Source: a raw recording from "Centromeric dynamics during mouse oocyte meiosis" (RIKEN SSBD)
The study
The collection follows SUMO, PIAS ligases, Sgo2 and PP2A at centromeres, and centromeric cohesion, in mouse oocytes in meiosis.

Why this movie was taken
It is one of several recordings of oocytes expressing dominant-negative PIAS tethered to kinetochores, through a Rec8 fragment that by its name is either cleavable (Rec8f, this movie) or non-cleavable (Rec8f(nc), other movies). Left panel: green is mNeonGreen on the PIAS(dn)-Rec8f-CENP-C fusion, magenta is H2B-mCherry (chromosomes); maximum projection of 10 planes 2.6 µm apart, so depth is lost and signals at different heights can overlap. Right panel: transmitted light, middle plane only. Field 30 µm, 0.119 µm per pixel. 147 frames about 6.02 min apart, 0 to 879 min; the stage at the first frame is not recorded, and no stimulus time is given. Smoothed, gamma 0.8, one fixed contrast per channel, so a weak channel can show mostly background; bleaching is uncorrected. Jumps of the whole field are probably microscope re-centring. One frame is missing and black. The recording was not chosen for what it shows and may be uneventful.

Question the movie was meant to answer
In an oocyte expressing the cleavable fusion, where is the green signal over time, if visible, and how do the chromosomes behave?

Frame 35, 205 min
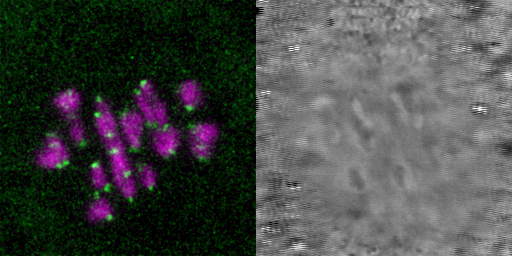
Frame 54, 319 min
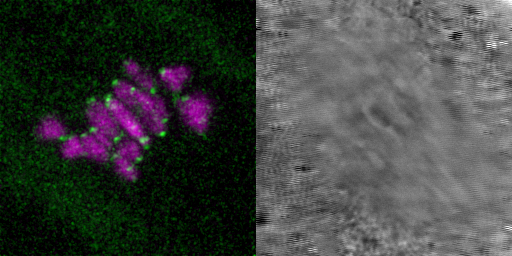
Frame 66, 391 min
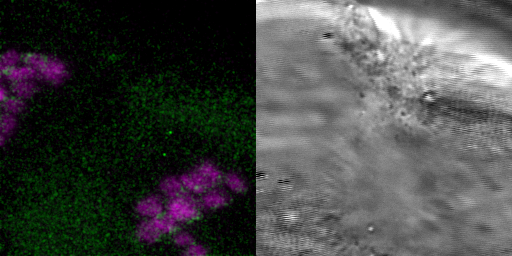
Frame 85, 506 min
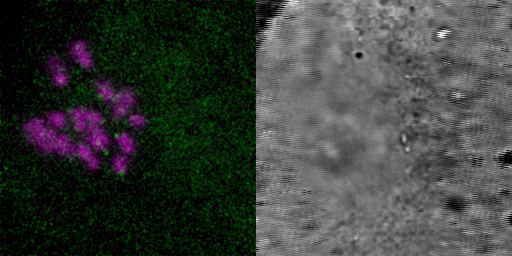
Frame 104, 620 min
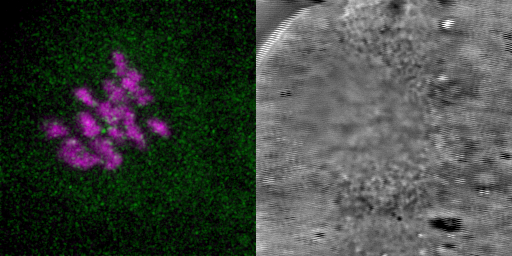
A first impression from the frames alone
Most remaining fusion signal leaves kinetochores in the same 6-12 min as homologues part. Seen: foci are present on linked bivalents at 373-385 min, reduced to a few dim ones at 391 min and near background at 397 min, while H2B stays visible. Earlier notes give foci falling to about 15-40% in cleavable oocytes and 50-80% in non-cleavable ones. Inference: a kinetochore-tethered Rec8 fragment may report separase activity at centromeres, where endogenous Rec8 is protected. If the fragment is cut there, either it escapes Sgo2-PP2A protection, or the protected zone does not include the outer CENP-C site. The non-cleavable loss shows that a second process also removes signal.

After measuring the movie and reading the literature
Cuttable kinetochore tag dims briefly as chromosomes part
In three of three mouse eggs a glowing tag held at kinetochores by a link named as cuttable dims by about a third to a half as chromosome pairs separate, but it looks almost as bright as expected again within about an hour, and whether the link is really cut was not tested.

First, what speaks against the finding. No test here shows cleavage: there is no uncleaved kinetochore reference, no separase inhibition and no raw z-stack. The loss does not last. In all 3 cleavable oocytes the foci return, 5-11 frames after separation, to 0.85, 0.74 and 0.90 of their earlier level, close to the 0.86, 0.82 and 0.91 predicted by their slow prior decline. Green summed over the set per H2B falls clearly in only 1 of 3. In meiosis II the foci are equally weak with both linkers.

What is seen: in 3 of 3 cleavable oocytes the brightest foci drop to 0.50, 0.61 and 0.67 in the first four anaphase frames, against 1.03, 0.74 and 1.02 in 3 non-cleavable oocytes. The same comparison at 239 earlier, overlapping positions never falls below 0.73. The order held in 8 of 8 early settings, narrowly in one; 3 against 3 cannot reach p = 0.05, and the 0.74 rests on two edge-cut frames.

In the main movie the foci halve at frame 66, when two sets first appear, and reach 0.37 at frame 67, still about four times the noise peaks. These two frames are badly placed: the sets touch the edge, H2B and cytoplasmic green both dim, and up to half of the background pixels are clipped to black. The maximum projection, with planes 2.6 µm apart, and the display floor could have produced part of the dip. Sister sets of one division differ twofold (0.80 v 0.43 in L32; 0.91 v 0.49 in non-cleavable L15). Yet frames 68-71 are off the edge, with the expected half of H2B, and foci are still 0.50-0.67.

I therefore hold partial cleavage at 55%, and projection, position and clipping as sole cause at 35%. Sister-kinetochore splitting was roughly tested: foci per set do not double in meiosis II, so I no longer use it. The recovery is unexplained.

The protection argument is untested. The fragment is tethered by CENP-C and is not shown to be in cohesin. The nearest paper I opened, PMC12017502, reports an H2B-tethered Rec8-mNeonGreen sensor cut just before polar body extrusion in mouse oocytes; endogenous centromeric REC8 is cut by late telophase I (PMC8629431). Only the CENP-C tether is left as new, and releasing it at anaphase is what the linker pair appears designed to do. The source is probably Ding et al. 2018 (cited), which I could not read.

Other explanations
1. Position, depth, max projection and clipping alone. FOR: H2B, cytoplasm and clipped pixels shift together; sister sets of one division differ twofold (L32 frame 72: 0.80 v 0.43; non-cleavable L15 frame 82: 0.91 v 0.49); foci recover. AGAINST: main frames 68-71 are off the edge and H2B total is as expected (0.49-0.52) with foci still 0.50-0.67; 3 v 3 order between constructs. 35% as sole cause.

2. Steady loss or bleaching. FOR: foci decline 0.5-1.6% per frame in both constructs. AGAINST the step: it predicts 0.91-0.97 in early anaphase. But it predicts the telophase level in cleavable oocytes well. 3% for the step.

3. Splitting of sister kinetochores into half-bright foci. Tested roughly: isolated foci per set in MII are 11-15 (cleavable) and 15-20 (non-cleavable) against 12-14 per half before, so no doubling; detection of dim foci is incomplete. AGAINST the step also by timing. 3% for the step; not established for MII.

4. CENP-C-site turnover. It should affect both constructs; no independent marker. 4%.

The recovery is unexplained: merging of foci in the compact plate, new loading, or better view.

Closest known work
PMC12017502 (nearest; opened, passages): H2B-mScarlet-hRec8-mNeonGreen and Scc1 sensors in mouse oocytes, cleaved with the same timing, confined to the final 30 min before polar body extrusion. Same: a Rec8 linker releasing mNeonGreen from chromosomes at meiosis I. Differs: H2B tether and an internal reference fluorophore. Left as new: only the CENP-C tether, with cutting unproved.

PMC12436617 (opened, passages): chromosome-bound Scc1 separase sensor in oocytes; cites Ding 2018.

PMC9656630 (opened, passages): review; Rec8 sensor cleavage needs Ser482.

PMC8629431 (opened, passages): endogenous centromeric REC8 is protected when separase activates but cleaved by late telophase I. Differs: endogenous cohesin.

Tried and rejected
- Top-15 foci before and after: unequal sampling; replaced by matched fractions.
- "Near background" and "most signal leaves" for good: rejected by noise peaks and recovery.
- 15-40% v 50-80% remaining: not reproduced; MII foci equal in both groups. Summed green/H2B at 15-25 frames is 0.49, 0.62, 0.77 (cleavable) v 0.90, 0.96, 0.73 (overlapping).
- Later MII green/H2B: cleavable 0.26, 0.53, 0.44 v 0.81, 1.37, 0.44 at 40-60 frames; not relied on, as H2B totals change up to twofold.
- My first draft's use of sister splitting to explain MII dimness: the foci count does not support it.

